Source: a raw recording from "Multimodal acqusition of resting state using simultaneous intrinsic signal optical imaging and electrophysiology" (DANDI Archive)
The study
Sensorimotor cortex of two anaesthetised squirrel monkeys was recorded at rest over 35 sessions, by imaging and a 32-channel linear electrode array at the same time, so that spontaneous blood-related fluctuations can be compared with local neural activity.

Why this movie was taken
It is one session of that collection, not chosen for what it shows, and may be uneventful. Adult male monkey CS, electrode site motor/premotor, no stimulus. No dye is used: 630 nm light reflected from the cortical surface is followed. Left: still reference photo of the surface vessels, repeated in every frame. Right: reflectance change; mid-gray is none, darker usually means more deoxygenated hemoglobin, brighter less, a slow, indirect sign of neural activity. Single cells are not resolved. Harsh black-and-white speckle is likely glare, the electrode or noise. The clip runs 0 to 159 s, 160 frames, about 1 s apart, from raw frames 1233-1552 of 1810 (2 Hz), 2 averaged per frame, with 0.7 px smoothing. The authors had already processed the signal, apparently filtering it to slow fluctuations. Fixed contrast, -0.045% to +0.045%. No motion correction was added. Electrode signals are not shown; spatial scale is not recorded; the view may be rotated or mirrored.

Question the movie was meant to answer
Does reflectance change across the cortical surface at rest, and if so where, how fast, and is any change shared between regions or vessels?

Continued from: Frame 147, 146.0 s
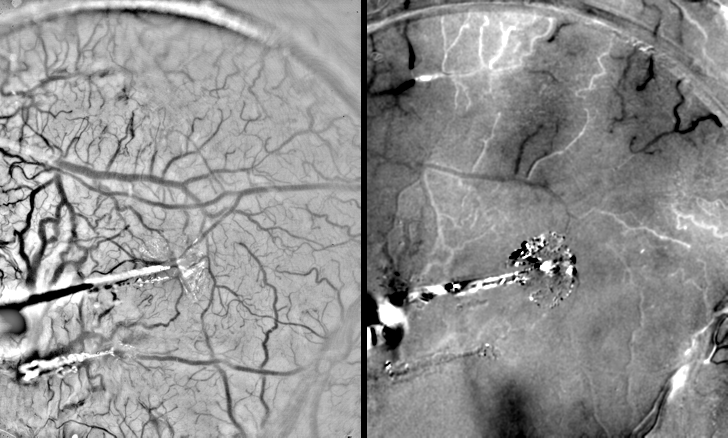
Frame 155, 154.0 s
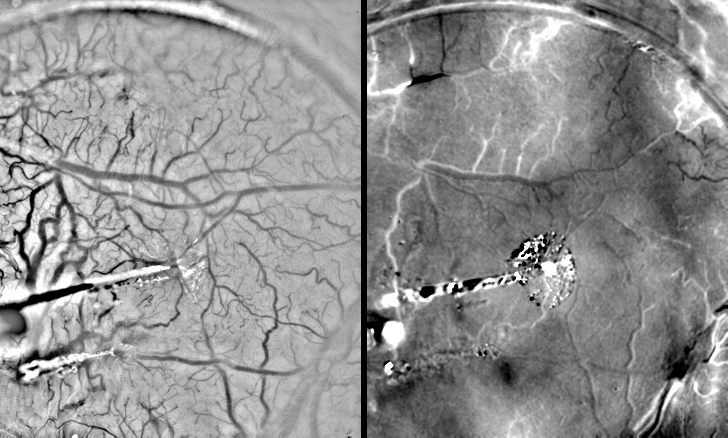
Oxygen supply recovers from two sides, and a dark pulse shows where the lateral patch probably drains. Tissue at the patch's rim end brightens by 149 s while its vessels are still dark, then the hooked vessel clears. Darkness moves into a long thin branch of the trunk's upstream fork, continuous from patch to trunk by 151–153 s, and brightness follows from the patch end by 154 s. This branch is therefore probably a vein carrying patch blood to the trunk, as the brightness that ran along it at 21–25 s also suggested.

Rim-side cortex also recovers. The short tributaries all turn bright by 153–154 s, brightening the trunk's rim-side wall toward its thicker end, while its opposite stream and the upstream trunk stay dark. The outer descending vessel, already faintly bright at 149 s, brightens further with that wall, while the inner one dulls. The loops' brightness shifts along the rim toward the patch.

Between these recovering territories, a low-oxygen band persists and extends toward the lateral cortex, where the bright feeder fades. Inflow is therefore probably regulated regionally, with venous mixing linking the territories.

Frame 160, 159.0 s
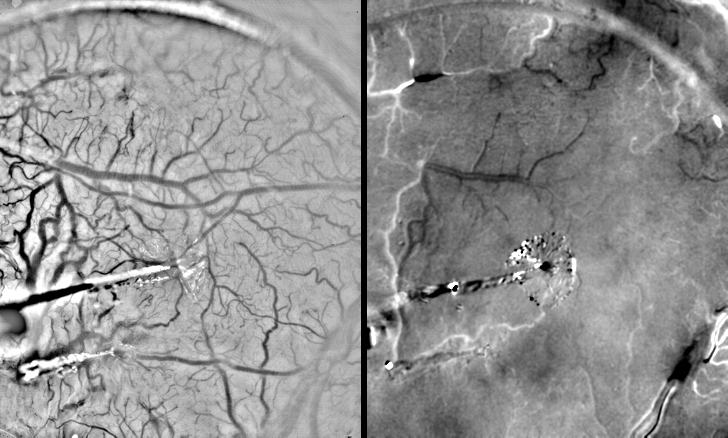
The two sides of the trunk exchange phase again. Rim-side tissue loses its excess oxygenated blood by 156–157 s and then darkens, while the low-oxygen band clears and lateral cortex brightens. The short tributaries fade together, then the forked one darkens from 157 s and a neighbour follows by 159 s. The trunk is now dark only from the fork's junction toward its thicker end, again fitting venous drainage. The outer descending vessel stays bright as inner ones darken, so their inputs remain separate.

The patch's bright blood does not visibly reach the trunk: the connecting branch fades in place by 156 s, leaving a bright vessel that ends in a hook. Dilution could explain this, but the patch-to-trunk drainage inferred at 154 s is now less certain.

Near the rim, a winding vessel darkens beside a still-bright loop. Below the electrode, another brightens as the dark focus diffuses. Resting changes are therefore regional, lasting seconds and partly linked through veins; their neural or vasomotor origin remains unresolved here.

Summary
Cortical arterioles set inflow, tissue extracts oxygen, and surface veins collect the remaining blood, so vein signal can report earlier states of the tissue it drains. Over 159 s, neighbouring territories of this resting cortex alternated between lower and higher deoxyhemoglobin relative to the field average. Veins carried the strongest changes, while a large vessel beside the trunk, probably its artery, stayed silent. Rim tissue began oxygen-rich (0 s), but its loops were dark at 37 and 83 s, bright at 88 and 106 s, dark by 125 s and partly bright again at 159 s. The mid-field trunk combined blood from rim-side and electrode-side tributaries: it was bright only downstream of the long tributary at 37 s, and dark only downstream of the forked tributary's junction at 159 s. The lateral patch reversed repeatedly and probably drains to the trunk (21–25 and 151–154 s). Recruitment order varied between cycles, weakening the idea of one fixed wave. Unequal inflow and oxygen use probably drive the tissue changes, but blood volume also affects this signal, and the neural or vasomotor cause is not shown.

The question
Partly answered. Reflectance clearly changes at rest, in rim tissue, trunk-side cortex, the lateral patch and their veins. Most fluctuation has periods of about 15–80 s, with individual reversals taking about 3–12 s, but the other sessions examined show nearly the same band, so filtering probably sets this range. Sharing is selective: the trunk's rim-side wall follows the short tributary it receives (correlation about 0.9), and connected vessels often change in sequence. Opposition between territories must be read cautiously. The field average stays near zero in every frame, far closer than independently fluctuating territories would give, so a shared component was almost certainly subtracted. A global change can therefore be neither seen nor excluded, and some opposition is imposed, as known for global-signal removal (PMC4923135). Fixed contrast saturates the strongest changes. Without a length scale or electrode data, the movie cannot give absolute speed or neural coupling.

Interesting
1. Blood streams run side by side in the trunk. The rim-side wall follows the short tributaries and the opposite wall follows the electrode-side branch (correlation about 0.8), often with opposite signs (45, 60–63, 100 and 154 s). Beyond the bend, an inner descending vein follows the electrode-side stream, while the outer one does not. Fairly confident; movement explained little of the pattern, but calibre change is not measured. Test with multi-wavelength oximetry and optical coherence tomography velocity profiles.

2. The rim's collecting vein changes about 1 s later at each step from its loops toward the outlet, but similarity falls along the way, and the outlet itself stays opposite, probably because side vessels join there. Venous transit could still make distant sites appear correlated or opposed without neural linkage. Moderately confident about transport within the collector, less about its effect on connectivity. Test with tracer-measured transit times, then recompute correlations with veins masked.

3. Adjacent tributaries can hold opposite phases, as at 83 s and 140–144 s, suggesting small drainage territories with separately timed inflow. Moderately confident; staggered transit, filtering or average removal could contribute. Test with unfiltered data, arteriolar diameter imaging, and electrodes in both territories.

